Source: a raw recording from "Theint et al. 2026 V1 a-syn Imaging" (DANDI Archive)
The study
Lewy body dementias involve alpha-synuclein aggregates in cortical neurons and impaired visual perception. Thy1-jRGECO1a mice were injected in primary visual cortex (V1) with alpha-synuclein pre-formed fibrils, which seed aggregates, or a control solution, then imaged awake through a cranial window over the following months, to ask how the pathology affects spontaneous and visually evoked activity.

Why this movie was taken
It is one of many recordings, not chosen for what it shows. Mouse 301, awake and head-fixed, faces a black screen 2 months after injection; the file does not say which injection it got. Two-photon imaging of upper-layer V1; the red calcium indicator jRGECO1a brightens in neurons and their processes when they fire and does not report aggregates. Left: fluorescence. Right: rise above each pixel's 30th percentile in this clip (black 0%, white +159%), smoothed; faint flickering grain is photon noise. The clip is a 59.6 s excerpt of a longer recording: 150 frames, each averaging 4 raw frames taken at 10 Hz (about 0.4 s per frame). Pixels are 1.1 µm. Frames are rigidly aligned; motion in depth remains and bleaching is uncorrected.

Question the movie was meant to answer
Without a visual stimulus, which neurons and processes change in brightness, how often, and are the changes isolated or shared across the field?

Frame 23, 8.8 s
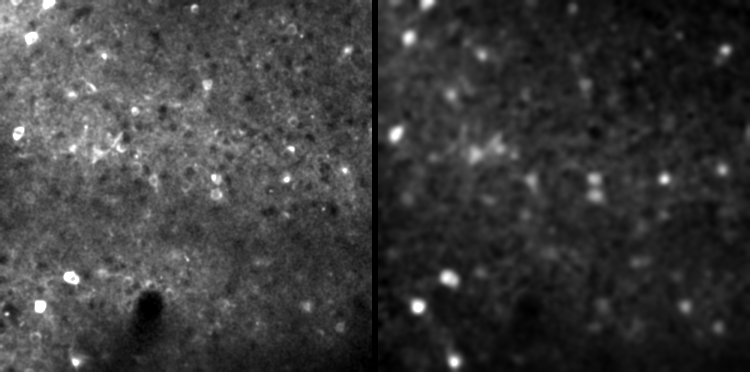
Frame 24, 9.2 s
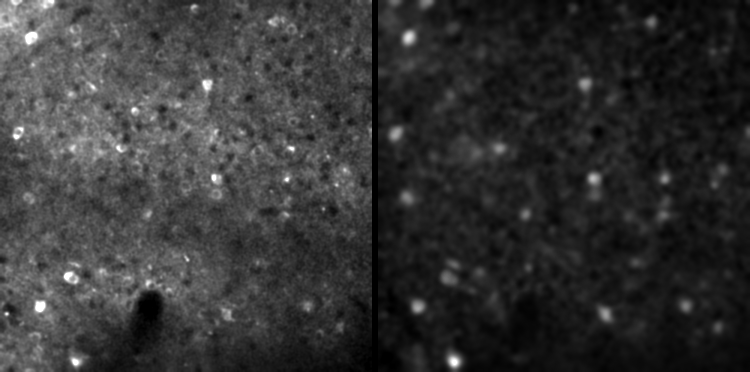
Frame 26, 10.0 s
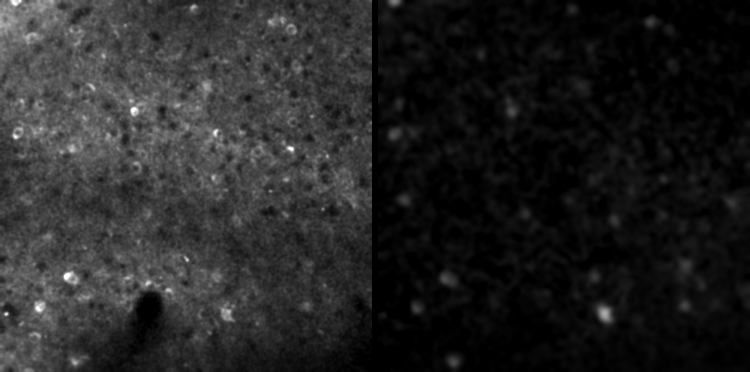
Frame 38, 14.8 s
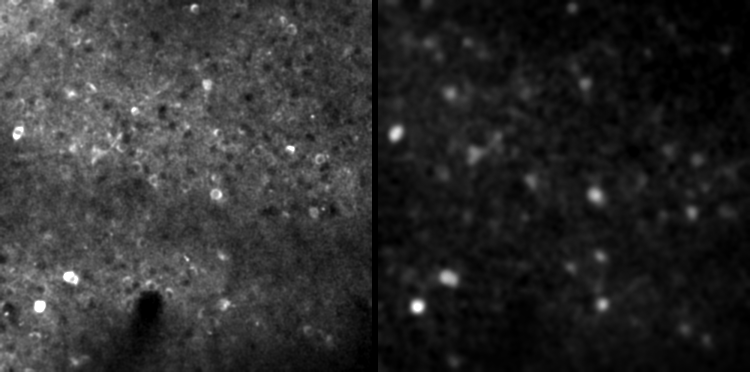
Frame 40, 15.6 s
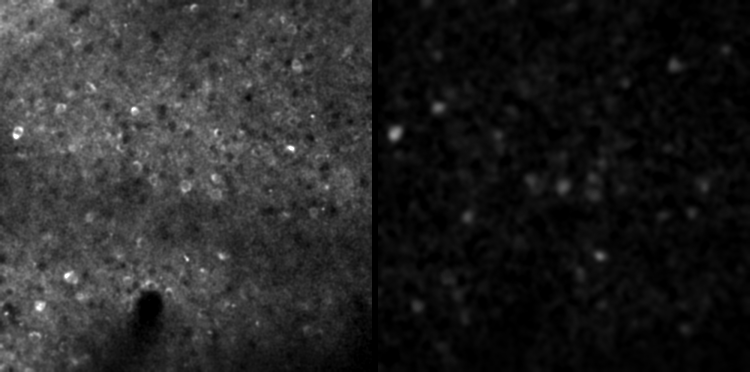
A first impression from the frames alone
Branched dendrites and the adjacent soma are active at different times, so the branches' parent cell is unidentified. The branches brighten sharply at 8.8 s and 14.8 s. The crescent soma beside them is clear only at 9.2 s, after the branches have vanished. It is weak or absent at 14.8-15.2 s, then brightens at 46.4, 49.2, 54.4, 56.0 and 59.6 s with no branch signal. This weakens my summary's statement that each process brightened with its own soma's burst. The branches may belong to an out-of-plane cell whose dendrites cross this plane, or they may carry local dendritic spikes uncoupled from somatic firing. At 15.2 s one limb outlasts the other, which suggests compartmentalised calcium. Assigning the branches to a deeper cell is inference.

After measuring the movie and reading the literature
Branched shape and crescent cell fire independently
In one minute of mouse visual cortex activity, a briefly glowing triangular shape and the crescent-shaped cell beside it often lit up without each other, so they are probably parts of two different neurons, though where the triangle's own cell body lies is not settled.

What cannot be run comes first: a z-stack to find the branched structure's soma, 10 Hz traces over the whole recording, and the same pair in another movie. Parentage is therefore untested. The population-matched and power tests that could be run are below.

The alternation as first described is wrong. The crescent cell is already bright with the branches at 8.8 s (+70%) and at 14.4 s (+61%), and the branches persist at 9.2 s (+29%).

Separate activity is nonetheless seen on other frames. The left triangular body is silent in 6 of the crescent's 9 episodes, shared in 2 and ambiguous in 1. The crescent is silent in 2 of the body's 4 episodes. At the crescent's largest transient (16.0 s), a body following it would reach about 18 noise units; it shows none. At 0.8 and 30.8 s, field-wide bursts, the body's shape reappears without the crescent.

Several results go the other way. The shared bursts overlap more than chance by frame (p about 0.013), though not by episode (p = 0.33), and 8% of control spots share both windows. The right limb is partly bright at 16.0 s, and its correlation with body and stem falls without the two bursts. The body is larger than all six comparison somata at the 40% cut, which fits a soma's edge poorly, and shows no nucleus. Around 40% of somatic events are reported to attenuate before layer 5 tufts (PMC6974354).

I conclude that the left body and the crescent are probably two neurons (about 0.85), for this one pair in this one minute. Whether the triangle is its neuron's soma edge (0.5) or a fork of an unseen cell's dendrite (0.35) is open. The limb that outlasts the body is real, but also fires alone, so an overlapping process is simpler than compartmentalised calcium.

Could processing have produced this? Averaging four frames hides order within 0.4 s, so shared bursts could be sequential, but it cannot remove a crescent transient's branch signal. A single optical plane can join separate structures in appearance, so apparent connection is weak evidence. Up to 20 pixels saturate, making peaks lower bounds. Focus may have shifted at 8.8 s. The 60 s excerpt gives few events, and rates cannot be generalised.

The nearest paper opened, PMC8815790, already describes transients from neighbouring cells and dendrites; nothing here is left as new. The injection is unstated, so nothing bears on alpha-synuclein.

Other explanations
(1) Crescent's own dendrite with local or decoupled calcium: body pattern without crescent at frames 3 and 78 would need dendritic events, and 6 of 9 somatic episodes would have to fail to reach a structure some 20 µm away. About 0.08; not excluded, since the link cannot be traced. 
(2) Neuropil or out-of-focus light: frames 3 and 78 are field-wide bursts and body vs population r = 0.45, but the pattern match argues against a purely diffuse source. 
(3) Motion: shifts 0.4 px or less; focus proxy normal at 37-39 but the lowest of 150 at frame 23. The same shape at 37-38 argues against. About 0.03. 
(4) Compartmentalised calcium in the limb: the limb end also fires alone, so an overlapping second process is simpler; about 0.15 for this sub-claim. 
(5) One cell, because they share two bursts: by episode, 2 of 4 overlap against a circular-shift mean of 1.25, p = 0.33; by frame, 3 shared frames gave p about 0.013, which does point towards linkage. 8% of 148 control spots were active in both windows, so shared input suffices.

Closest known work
PMC8815790 (opened by passages), nearest: shows transients in one neuron's trace that come from a neighbouring neuron or a dendrite, recognised because their spatial profile does not match the cell. Same: adjacent sources told apart by shape and time. Differs: an unmixing method, not this preparation. PMC6974354 (opened by passages): awake V1 layer 5 cells, sibling tuft branches r = 0.92, about 3% branch-specific events, almost all tuft events also in the soma, but around 40% of somatic events attenuated on the way to the tuft. The last point means a soma event without a dendrite event is not by itself proof of two cells. Differs: reconstructed cells, layer 5, distances to the tuft. PMC6664352 (abstract only): inference from one compartment. PMC5686812 (abstract only): layer 2/3 soma and dendrite imaging in an Alzheimer model. Left as new: nothing beyond one more example.

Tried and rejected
First shape detector missed the known case; counts discarded, revised detector used. Stem and limb were dropped as main evidence: stem lacks power in most episodes, limb adjoins the crescent. 'One connected object' from the seed map was withdrawn for the limb after the correlation weakened without the two bursts. Other co-active somata (r 0.67 and 0.55) were not assigned as parents, being unconnected in the plane.

